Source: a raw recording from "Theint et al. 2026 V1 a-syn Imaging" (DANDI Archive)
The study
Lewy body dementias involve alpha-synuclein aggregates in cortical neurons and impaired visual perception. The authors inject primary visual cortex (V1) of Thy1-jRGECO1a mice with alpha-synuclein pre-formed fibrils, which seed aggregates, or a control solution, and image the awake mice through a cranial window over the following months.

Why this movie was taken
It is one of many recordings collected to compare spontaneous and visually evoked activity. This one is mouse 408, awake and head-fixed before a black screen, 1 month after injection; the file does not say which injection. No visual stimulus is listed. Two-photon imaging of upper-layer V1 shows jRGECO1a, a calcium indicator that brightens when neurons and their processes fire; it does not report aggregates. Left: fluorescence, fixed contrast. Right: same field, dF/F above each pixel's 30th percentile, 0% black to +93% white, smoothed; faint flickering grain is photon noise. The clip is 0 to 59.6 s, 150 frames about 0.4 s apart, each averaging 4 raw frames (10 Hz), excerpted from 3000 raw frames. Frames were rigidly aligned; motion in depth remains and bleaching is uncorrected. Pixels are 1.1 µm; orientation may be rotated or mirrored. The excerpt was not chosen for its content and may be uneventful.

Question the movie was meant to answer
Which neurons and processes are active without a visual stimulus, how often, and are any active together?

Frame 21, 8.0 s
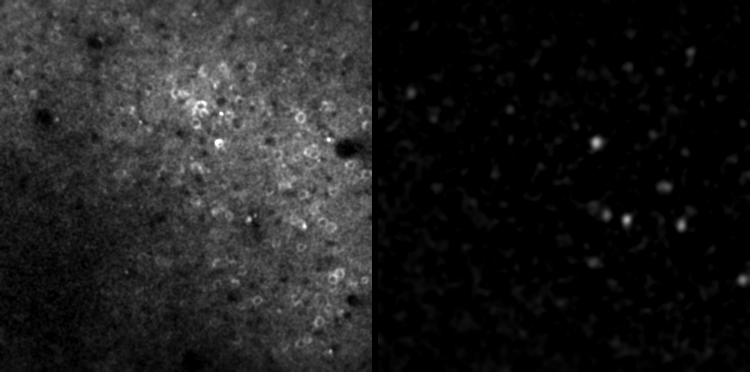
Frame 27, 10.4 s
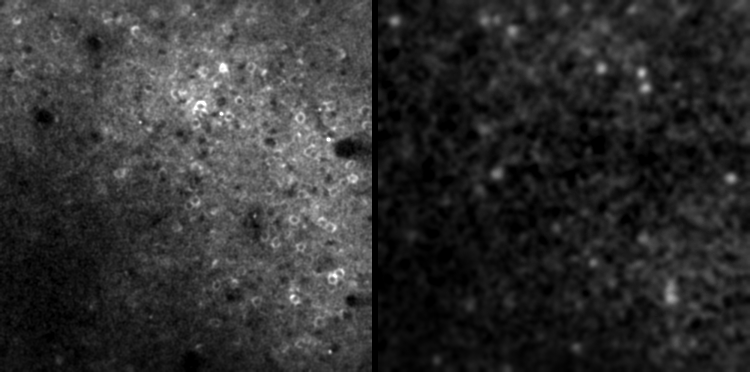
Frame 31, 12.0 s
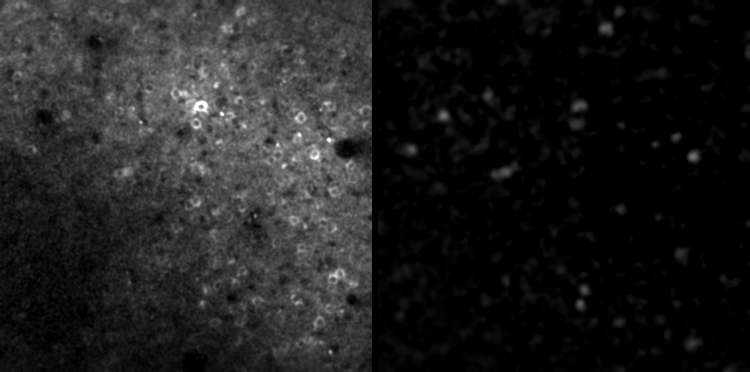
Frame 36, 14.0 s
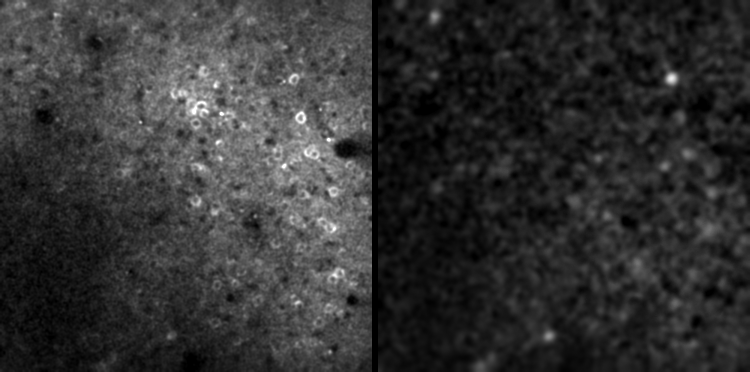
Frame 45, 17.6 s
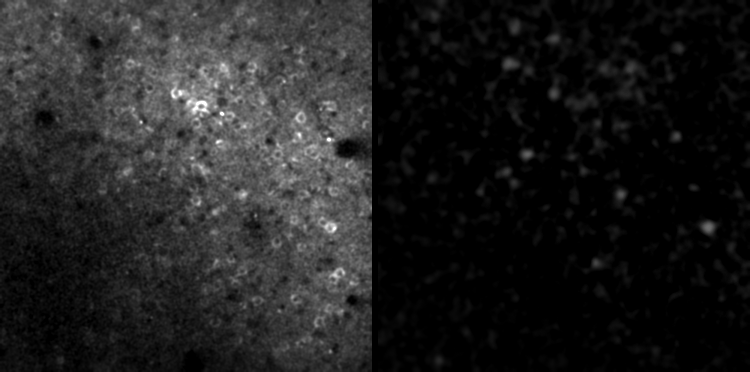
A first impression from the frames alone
The quiet-period pair may belong to a larger set of compact bodies that appear when neuropil is lowest. Seen: the notes follow two bodies. In the close-ups, two further bodies to their right seem to return at matching positions. All four are up at 8.0 s. The two right-hand ones and the gap body are up at 28.8 s. The original pair is up at 39.2 s with one right-hand body faint. The two right-hand ones are up without the pair at 40.8 s. Neuropil is near or below baseline each time. Established: arousal-related recruitment would normally raise cells along with neuropil. Inference: this could be a loose assembly favoured in quiet states, with changing membership, or a layer of bodies just outside the plane that small depth excursions reveal. The changing subsets fit one fixed depth excursion poorly.

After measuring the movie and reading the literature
A few cells brighten when surrounding tissue dims
In one minute from an awake mouse's visual cortex, four small bodies lit up as two loosely linked pairs when the surrounding tissue was dim, but only one reliably ran opposite to the field, and the pairing did not hold in the last 12 seconds after the image shifted.

Most of this field rises and falls together: the median active site follows its brightness at r = 0.45. The first reader noticed four compact bodies apparently doing the opposite, and the frames are described correctly: four up at 8.0 s, three at 28.8 s, A and B with a weak D at 39.2 s, C and D at 40.8 s, all four moments 7-10% below the neuropil trend.

Three things stand in the way of a larger claim. No pupil, running or depth record exists, so a quiet brain state is untested. In the last 30 frames, after the image shifts, the coupling disappears (A-B 0.20, C-D -0.17). And faint changes in otherwise quiet structure follow A and B more repeatably than 99% of ordinary site pairs, as residual motion, or unseen co-active processes, would produce; C and D show no such excess.

What remains is narrower. In the first 120 frames three or more bodies are up in 6 frames against 0.36 expected, flattered by their having been picked for coinciding. A-B and C-D rank third and fourth among 12,222 distant pairs and survive removal of neuropil. Links between the two pairs are mostly no better than chance. All four are up together only once. They are two pairs rather than one set.

Nor are all four contrary. Only B, 1 of 158 active sites, runs below -0.1 against the field in both halves of the record, and even B had strong events at 52 s while the field was bright. A is slightly negative; C and D are unrelated to the field, and their opposition after subtraction is matched by 2-3.5% of unchanging bright spots. In mouse 600, whose movie hardly moves, 3 of 148 sites are negative in both halves and rise together. In the other four movies 0 of 351 are, including an overlapping field in the same mouse under gratings.

The best reading is real activity of a rare minority outside the common fluctuation, with depth motion a serious rival for A and B. Averaging four raw frames hides event order and could blend in jitter; the bodies are nevertheless visible in plain fluorescence, so display scaling did not create them. The kind is known: in mouse V1 some excitatory cells fire in inactive periods and fluctuate together (PMC9279161). What might be new, small groups shifting with each neuropil dip, is not secured. The source paper could not be opened.

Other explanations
1. Depth or residual motion (about 25% for A-B, about 10% for C-D). For: A+B residual pattern in the top 1% of ordinary pairs, alignment shifts up to 7 raw px, displacement at frame 124, coupling lost after it. The same pattern could come from unsegmented co-active processes. Against: changing subsets, flat puncta, inverse sites in the steady mouse 600 movie. Limit: injecting 10% of the post-124 displacement barely moved the score (0.302 to 0.316), so small excursions are not excluded.
2. Background subtraction or display contrast (about 40% as main cause of the inverse look of C and D, about 20% for A, under 10% for B). For: of 200 bright static sites, 2-4.5% are as negative as C, D or A after subtraction, 0.5% as negative as B; C and D raw r is about 0.
3. Chance or selection (about 10% for each pair; about 45% for the link between pairs). For: bodies picked for coinciding, 120 frames, held-out failure, 21 of 12,222 distant pairs reach 0.5. Against: A-B and C-D rank 3rd and 4th.
4. Two parts of one neuron (about 10%). For: compact profiles. Against: A-B ratios differ (frame 21: 0.50/1.03; frame 100: 0.49/0.13).
5. Alpha-synuclein pathology: untestable, injection not stated.
Could processing alone do it? Each frame averages 4 raw frames (0.4 s), so order within an event is lost and brief depth jitter is blended in; rigid alignment leaves depth motion. The dF/F panel exaggerates contrast when the field is dark, but the four bodies are visible in the fluorescence panel. The one-minute excerpt was not chosen for content but is 600 of 3,000 raw frames.

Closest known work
Nearest: PMC9279161 (opened, passages): mouse V1 two-photon imaging of spontaneous activity. Some excitatory cells have negative weights on the main population component, fire during inactive periods, and at times share low-frequency synchronized fluctuations. Same: area, inverse minority, co-activity. Different: behaviour measured, grey screen, hundreds of cells. Left as new: at most the matching to sub-second neuropil dips in small changing groups, which is not secured here.
PMC9512619 (opened, passages): 21.3% of visual-cortex neurons are 'depressed' after fidgets. Same: inverse state coupling. Different: aligned to fidgets, no small groups.
PMC11934222 (opened, passages): a minority of rat frontal pairs is anticorrelated in nonREM sleep. Different species, area, state.
PMC5955878 (abstract only): a small V1 pool activates or stays neutral while most cells fall silent in absence seizures. Different state.
PMC6181368 (opened, passages): Thy1-jRGECO1a labels layers 2/3 and 5; indicator accumulates in lysosomes, relevant to the fixed puncta.

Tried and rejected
- First split-half residual test was uninformative: an ordinary ROI scored 0.30 because active sites were not masked. Repeated in a check with active sites masked and 200 ordinary pairs; A+B came out against me (top 1%), C+D ordinary.
- Body E (325,104): raw r -0.28 overall, but -0.39 then -0.03 in the halves, so I dropped it as a reliably inverse body.
- Body F (12,97): subtracted p 0.054.
- Background-subtracted maps: dominated by vessels and dark gaps.
- Automatic detection in a check missed A; fixed coordinates were used.
- Counting raw r below -0.2 against shifted g: observed 2 against a shifted mean of 3.9, and 3 against 4.3 in mouse 600. This does not support an excess; shifting also removes the shared positive background, so split halves were used instead.
- 3-MAD threshold was too strict for frequently active A.

